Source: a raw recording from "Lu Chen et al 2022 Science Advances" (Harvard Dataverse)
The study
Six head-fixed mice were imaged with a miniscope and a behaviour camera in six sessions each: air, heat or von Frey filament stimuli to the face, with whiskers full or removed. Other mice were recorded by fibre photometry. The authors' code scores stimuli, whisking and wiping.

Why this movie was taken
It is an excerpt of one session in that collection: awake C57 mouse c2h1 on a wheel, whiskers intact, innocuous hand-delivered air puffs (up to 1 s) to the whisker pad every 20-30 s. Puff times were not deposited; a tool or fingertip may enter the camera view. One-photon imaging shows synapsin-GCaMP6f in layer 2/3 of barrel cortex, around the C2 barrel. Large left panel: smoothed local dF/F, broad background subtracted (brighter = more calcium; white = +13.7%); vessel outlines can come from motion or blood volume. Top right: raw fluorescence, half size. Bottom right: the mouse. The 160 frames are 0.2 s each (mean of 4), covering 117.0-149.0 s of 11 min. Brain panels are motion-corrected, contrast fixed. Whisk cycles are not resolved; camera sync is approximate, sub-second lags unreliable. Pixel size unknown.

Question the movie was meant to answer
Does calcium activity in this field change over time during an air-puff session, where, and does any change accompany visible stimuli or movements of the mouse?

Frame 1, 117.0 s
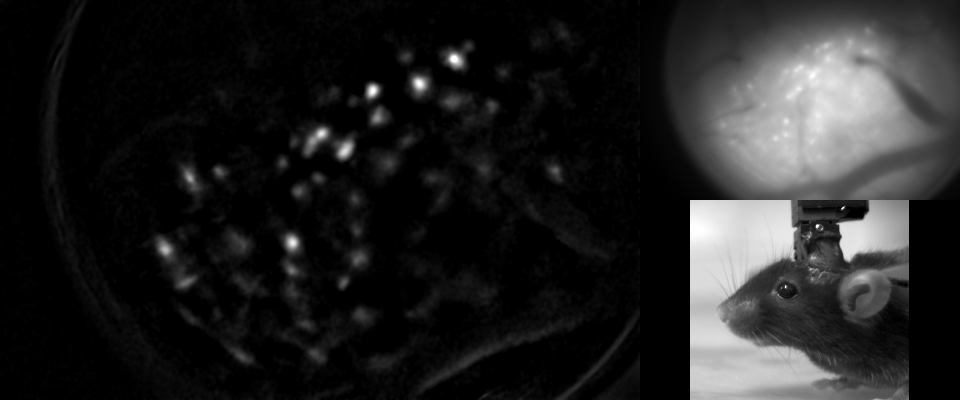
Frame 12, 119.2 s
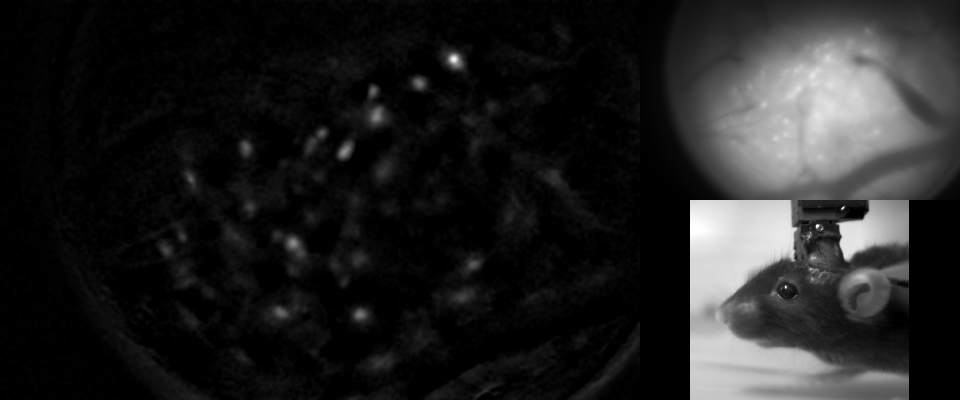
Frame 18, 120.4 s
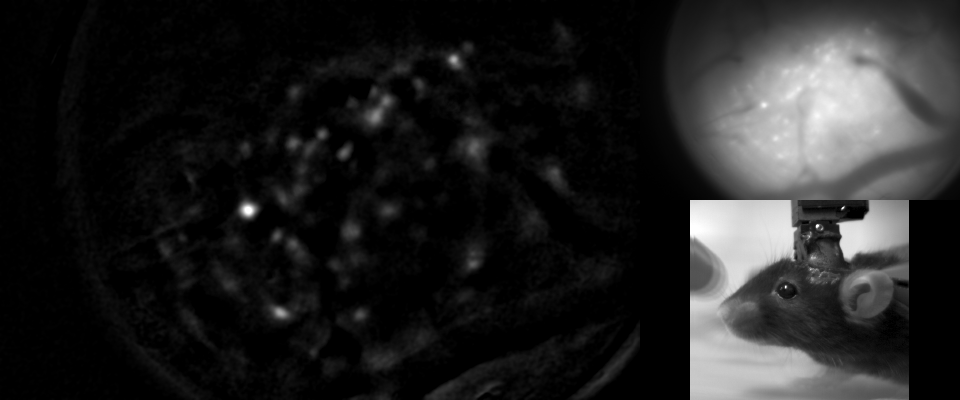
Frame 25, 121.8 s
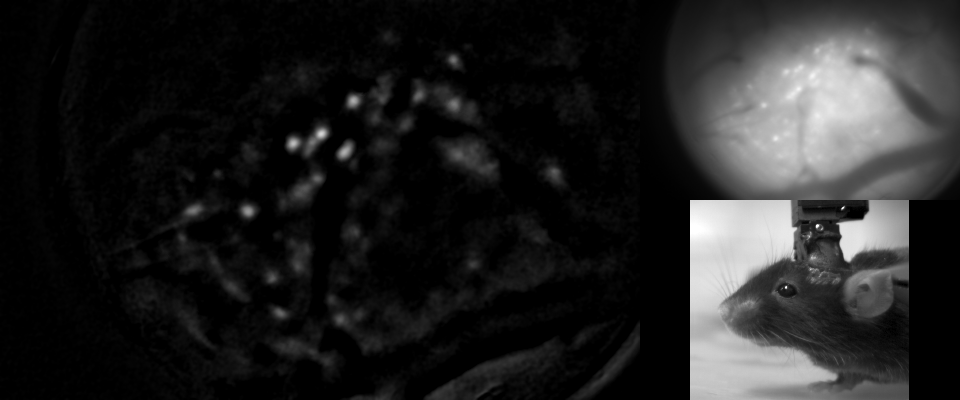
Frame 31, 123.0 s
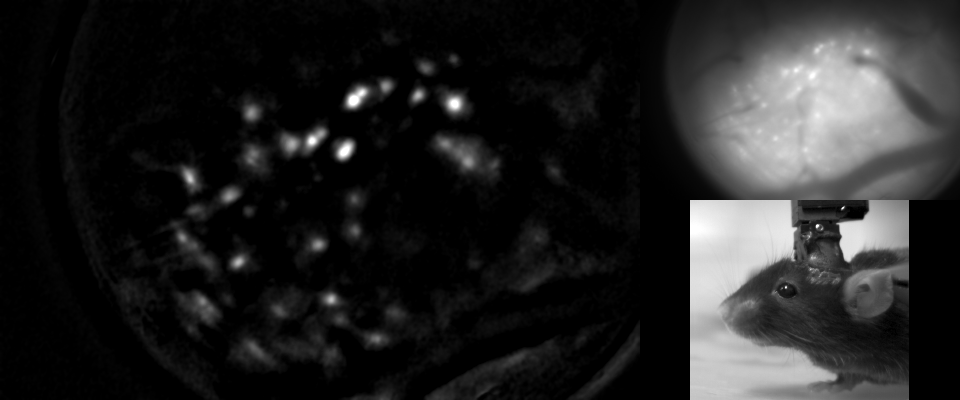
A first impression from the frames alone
Two partly distinct cell sets alternate: one recurs about 5 s after each tool approach, the other before an approach or long after one. Seen: at about 126.1 s and again at about 146.2 s the same sites are bright. They are the cell beside the central vessel, the obliquely elongated lower-left cell, a compact outer-side cell, and a small cell at the upper end of the band. Both times fall about 5 s after an eyelid closure at the tool (121.1 and 141.2 s) and 1-2 s after a bout ends. A different group (a round lower-cluster cell, a cell at the field's lower middle and, less consistently, a cell on the outer flank) is visible at 117.8-119.6 s and again at 134-139 s. That is before the first approach, and then long after the first and before the second. The bouts ending at 133.7 and 138.2 s, with no recent tool, were followed mainly by this second group. Inference: which cells join after movement may depend on recent stimulus history or on a slow state of about 20 s, so post-movement recruitment may not be one fixed ensemble. Focus alone is a weak explanation, because the central vessel is positive in both sets (126 and 136.9 s). The split is imperfect: at 117.0 s cells of both sets are on. There are only two repeats.

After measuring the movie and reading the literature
Alternating cell sets are a few picked cells
In one mouse, three or four of 99 measured spots light up after both tool approaches and not in between, but overall the two moments share only 5 active spots where chance predicts about 7, so two alternating cell groups are not shown.

The test that would decide the claim, comparing all puffs of the 11-minute session, cannot be run: only a 32 s excerpt with two approaches is available. The tests that could be run came out against two alternating populations, with one leaning the other way.

The named cells do what was described. The vessel, oblique, outer and upper cells are bright near 126 and 146 s and nearly dark at 134-136 s; the round, lower-middle and outer-flank cells do the reverse.

The step to two cell sets fails. The upper cell is as bright at 118 s, with the wrong group; the vessel cell also rises after 121.6 s and the outer cell, more weakly, after the no-tool bout at 138.3 s. The second group does not rise after that bout; it is fading. Two of its three cells were already rising before the 133.9 s bout end. The excerpt holds one full onset of that group.

Among 99 spots, the two post-tool moments share 5 active where chance gives 6.8; the two second-group moments share 3 where chance gives 4.0. A half-shared pattern would have given r about 0.35; the value is -0.19. The raw panel, without display clipping, agrees: 6 against 6.8 and 3 against 4.7. In 0 of 5 other movies are the 4-6 s windows unusually alike.

Against me: spots obeying the strict rule number six where shifts give 2.9 (joint p = 0.057), and seven where shifts give 3.0 in the raw panel (p = 0.0225). The rule and epochs were picked from this movie, so these values are optimistic, but a tiny subset is not excluded. The 134 and 138 s blocks also share more than chance, though they are neighbours.

What is seen is turnover: activity changes in blocks, and 146 of 260 onsets fall within 1 s of six bout ends, 100.8 expected. That is one movie; cause untested. That the named cells were matched by chance is my inference.

If a subset is real it need not concern the tool: set A is bright in quiet periods when the central vessel's contrast is low. Lateral motion over the vessels is tiny, but a left-field shift follows the sets and may be biased by the same flashing cells; depth change is not excluded.

The source paper was not found; the record is silent. Nearest opened work is state-tuned cells in running mice. Dependence on recent stimulus history would be new, and is not shown.

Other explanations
1. Small subset linked to time since the tool (about 9%): 3-4 strict cells; two repeats only, no population repeat elsewhere.
2. Small subset linked to stillness or vascular state rather than the tool (about 10%): set A is bright in quiet periods when central-vessel raw contrast is low (0.109, 0.100, 0.107 vs 0.113-0.148 otherwise), and the vessel cell follows the vessel strip (r = 0.83). Against: oblique and outer cells lie far from that vessel, and 134-136.5 s was quiet too. Not separable from tool time here.
3. Focus or motion artefact (about 4% as the whole account): displacement by epoch is at most 0.2 full-size px over central vessel and vein, and vein sharpness difference does not predict similarity (r = 0.02). Against this dismissal: a left-field box shifts +0.5 to +1.0 px in set A epochs and -0.5 to +0.1 px in the others, and similarity falls with displacement (r = -0.38). Both may be biased by the flashing cells inside the boxes. Pure depth change not excluded.
4. Movement state: move-move pairs >8 s apart are slightly more alike than rest-rest (-0.088 vs -0.143; 0 of 140 shifts as large). Small.

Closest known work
Nearest opened: PMC6565743 (passages), layer 2/3 and 5 imaging in barrel cortex of head-restrained running mice. Same area and behaviour; reports running modulation and Run, Touch, Integrative and rare Rest cells. Differs: nothing in the passages read on sets alternating with time since a stimulus. What would be new is dependence on recent stimulus history, which is not established here.
PMC8376248 (passages): visual cortex layer 2/3 ensembles, stable and transient over days. Differs: area and time scale.
PMC5766587 (passages): somatosensory slices with two slowly anti-correlated ensembles. Differs: in vitro, superficial versus deep layers, no stimulus.
PMC9633707 (abstract only): unstable whisker tuning over days.

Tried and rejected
Raw, z-scored and rank correlations and top-20 overlaps did not make 126 and 146 s alike (raw r = 0.21, z -0.18, Spearman -0.09; top-20 overlap 4 or 3, chance 3.5). The 126-146 s block is at the 50th percentile of separated blocks, 36th in the raw panel. Blink-aligned similarity is 0.07 or lower at every sampled time. Processing check: the raw panel, with no 30th-percentile clipping, gives the same traces (median r = 0.97) and the same pairwise result, so the display projection did not make it. Same mouse, trimmed: vessels register (shift about -20 px) but most named cells have no matching active ROI; inconclusive. In the first 2 s after the tool, two of five other movies (c2h1 trimmed, c2h2 intact) had unusually similar patterns (0.01, 0.02): a different claim, uncorrected. 10 of 99 ROIs saturate in the dF/F panel.

